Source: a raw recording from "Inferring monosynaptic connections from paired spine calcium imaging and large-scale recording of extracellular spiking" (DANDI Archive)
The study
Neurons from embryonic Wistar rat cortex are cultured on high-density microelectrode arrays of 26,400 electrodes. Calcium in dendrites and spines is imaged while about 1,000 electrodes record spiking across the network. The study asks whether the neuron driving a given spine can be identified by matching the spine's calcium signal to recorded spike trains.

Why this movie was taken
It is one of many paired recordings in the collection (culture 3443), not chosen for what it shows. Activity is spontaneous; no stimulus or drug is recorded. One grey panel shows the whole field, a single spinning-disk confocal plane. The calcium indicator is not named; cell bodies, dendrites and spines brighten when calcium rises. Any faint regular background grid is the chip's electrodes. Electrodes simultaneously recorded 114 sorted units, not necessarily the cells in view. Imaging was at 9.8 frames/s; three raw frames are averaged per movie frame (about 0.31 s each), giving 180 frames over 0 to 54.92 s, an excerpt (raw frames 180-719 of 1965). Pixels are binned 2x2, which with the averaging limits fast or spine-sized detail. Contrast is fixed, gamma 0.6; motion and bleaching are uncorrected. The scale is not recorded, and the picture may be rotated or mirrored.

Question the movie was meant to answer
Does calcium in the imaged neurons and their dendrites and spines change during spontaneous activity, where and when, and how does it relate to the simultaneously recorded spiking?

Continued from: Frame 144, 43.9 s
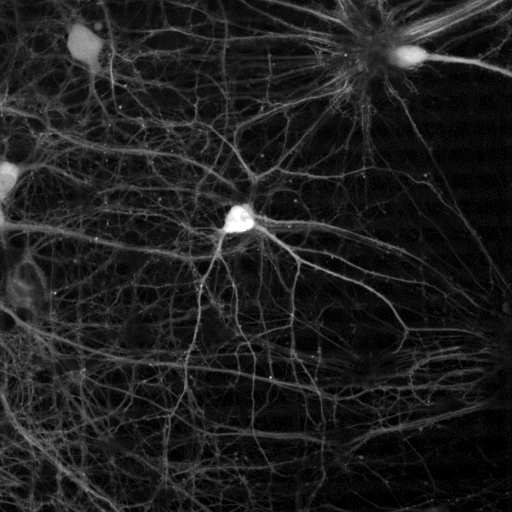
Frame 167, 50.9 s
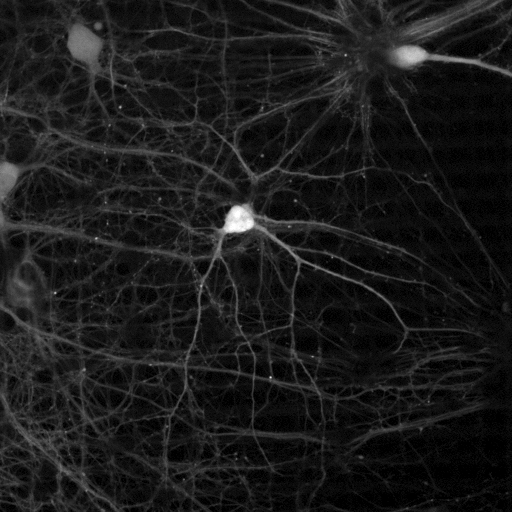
The network fires two more collective bursts, then clears its calcium again. The signal present at 43.9 s has faded by 45.1 s. At 46.0 s calcium jumps within one movie frame in the mesh, thick dendrites, edge neuron, ringed cell and central neuron's dendrites, one of the strongest bursts of the recording so far, and it is already falling at 46.3 s. The field reaches its lowest level near 48.5 s, when the edge neuron's nucleus and cytoplasm look nearly alike.

At 48.8-49.1 s the ringed cell rises by about 30% and the central neuron's dendrites by about 20%, while the edge neuron and the mesh stay at rest. A full burst follows, starting at 49.4 s and peaking at 49.7 s. The fine mesh fills, knobs light up along neurites near the upper neuron, and the edge neuron shows a bright rim around its nucleus.

By 50.9 s thin neurites are near baseline while the edge soma is still slightly raised, again fitting slower clearance there. The stout-process neuron responds to both bursts, with about 80% gains in its process. The two bursts differ in how they began: the ringed and central cells were active before the second, but the first ignited almost everywhere at once, so this pair of cells is not needed early in every burst.

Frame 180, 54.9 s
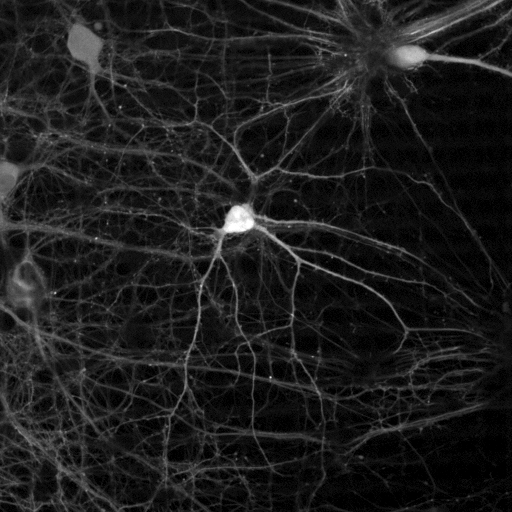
The network fires one more field-wide burst, clears its calcium, and ends the movie with a partial event that may be the start of another. From 51.5 s, about 1.8 s after the 49.7 s peak, the mesh, thick dendrites, central neuron and edge neuron's rim light up together, peaking at 51.9 s. By 52.2 s the fine mesh has lost over half of its rise while the edge soma stays bright, again fitting faster clearance from small compartments. Calcium sinks to a low by 54.6 s, apart from a small rise in the ringed cell and the central dendrites at 54.3 s.

At 54.9 s the ringed cell with its descending process gains about 80%, the hub fibres some 60% and the central neuron's dendrites nearly half. The mesh, the upper neuron and the stout process gain about a third, and the edge neuron and its thick neighbouring dendrites about as much or less, far below their full burst response. Recruitment is therefore broad but uneven, as at 36.5 and 42.6 s. The central and ringed cells and the hub fibres probably share an early-firing group, though a common unseen driver remains possible. The excerpt stops before showing whether a full burst follows. Such staggered recruitment should help spike matching more than full bursts do.

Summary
This cultured cortical network repeatedly fires together. Recurrent excitation probably recruits many neurons within a few hundred milliseconds; spikes and glutamate receptors would admit calcium, which pumps and stores then clear. Field-wide rises peaked near 0.3, 3.7, 7.4, 9.8, 12.9, 16.0, 19.6, 23.0 and 25.8 s, with a weaker one at 18.4 s. After a five-second pause, four bursts came about two seconds apart (30.7, 32.5, 34.7 and 36.8 s). Others followed at 40.2, 43.6, 46.0, 49.7 and 51.9 s, and a partial one was rising at 54.9 s.

Every cell in view joined the full bursts, but with different sizes and speeds. The mesh and the edge neuron gained most in proportion, the central neuron's dendrites roughly doubled, and the bright somata of the central and stout-process neurons gained about a third. Fine neurites lost half their signal in about a quarter of a second, the brightest somata in about 0.8 s. Between bursts the central and ringed cells showed small events of their own (22.4, 28.8, 49.1 s).

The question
The movie answers the question largely at the network level. Calcium clearly changes in somata, dendrites and the mesh, as the quiet field at 21.2 s beside the bursts at 30.7 and 34.7 s shows. Spine signals are only suggested: knobs near the upper neuron brighten at 23.0 and 30.7 s, but binning and averaging leave spines and boutons indistinguishable. One fine branch below the central neuron brightened alone at 21.2 s.

The electrode record's listed peaks of network firing match the calcium. Each of the 18 peaks of 70 or more spikes per 0.25 s accompanies a field-wide rise, which peaks within about 0.4 s; the smaller peaks at 18.1 and 54.8 s match the weaker and partial events. Three still smaller peaks (2.3, 28.0, 29.2 s) bring no field-wide rise. Among large bursts, spike count does not clearly predict calcium size. The 114 units are not matched to these cells, so no spine is tied to a presynaptic neuron, and synchrony would make such matching hard during bursts.

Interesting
First, the central and ringed neurons and fibres at the hub may belong to an early-firing group. Some of them rose before the rest around 2.8-3.7, 6.1-7.4, 36.5-36.8, 42.6-43.6 and 48.8-49.7 s. Elsewhere neurons that lead network bursts have been described in such cultures [PMC3704672]. I am fairly confident that the central and ringed cells can be active apart from the edge group, but not that they lead: several bursts (46.0, 51.9 s) began everywhere at once, and their activity at 28.8 s was followed by no burst for nearly two seconds. Aligning unaveraged calcium traces and spikes across all bursts, then silencing or stimulating these cells, would test this.

Second, the edge neuron's nucleus lags its cytoplasm: its rise trails by less than a movie frame, and its decay is slower, so the two draw level about 0.6 s after the burst frame (34.7-35.3 s). Calcium probably diffuses inward; in hippocampal neurons the nuclear envelope is no measurable barrier [PMC1950097]. I am fairly confident of the lag, less so of its cause, since indicator may behave differently in the nucleus. Faster imaging with a nuclear-targeted indicator would help.

Third, the brightest neurons give the smallest and slowest signals. The stout-process neuron is not silent: its process gains 45-85% with every full burst. Dense indicator that saturates and buffers calcium, high resting calcium or large cell volume could explain this; confidence is low. A lower-affinity indicator with patch recording would separate these possibilities.

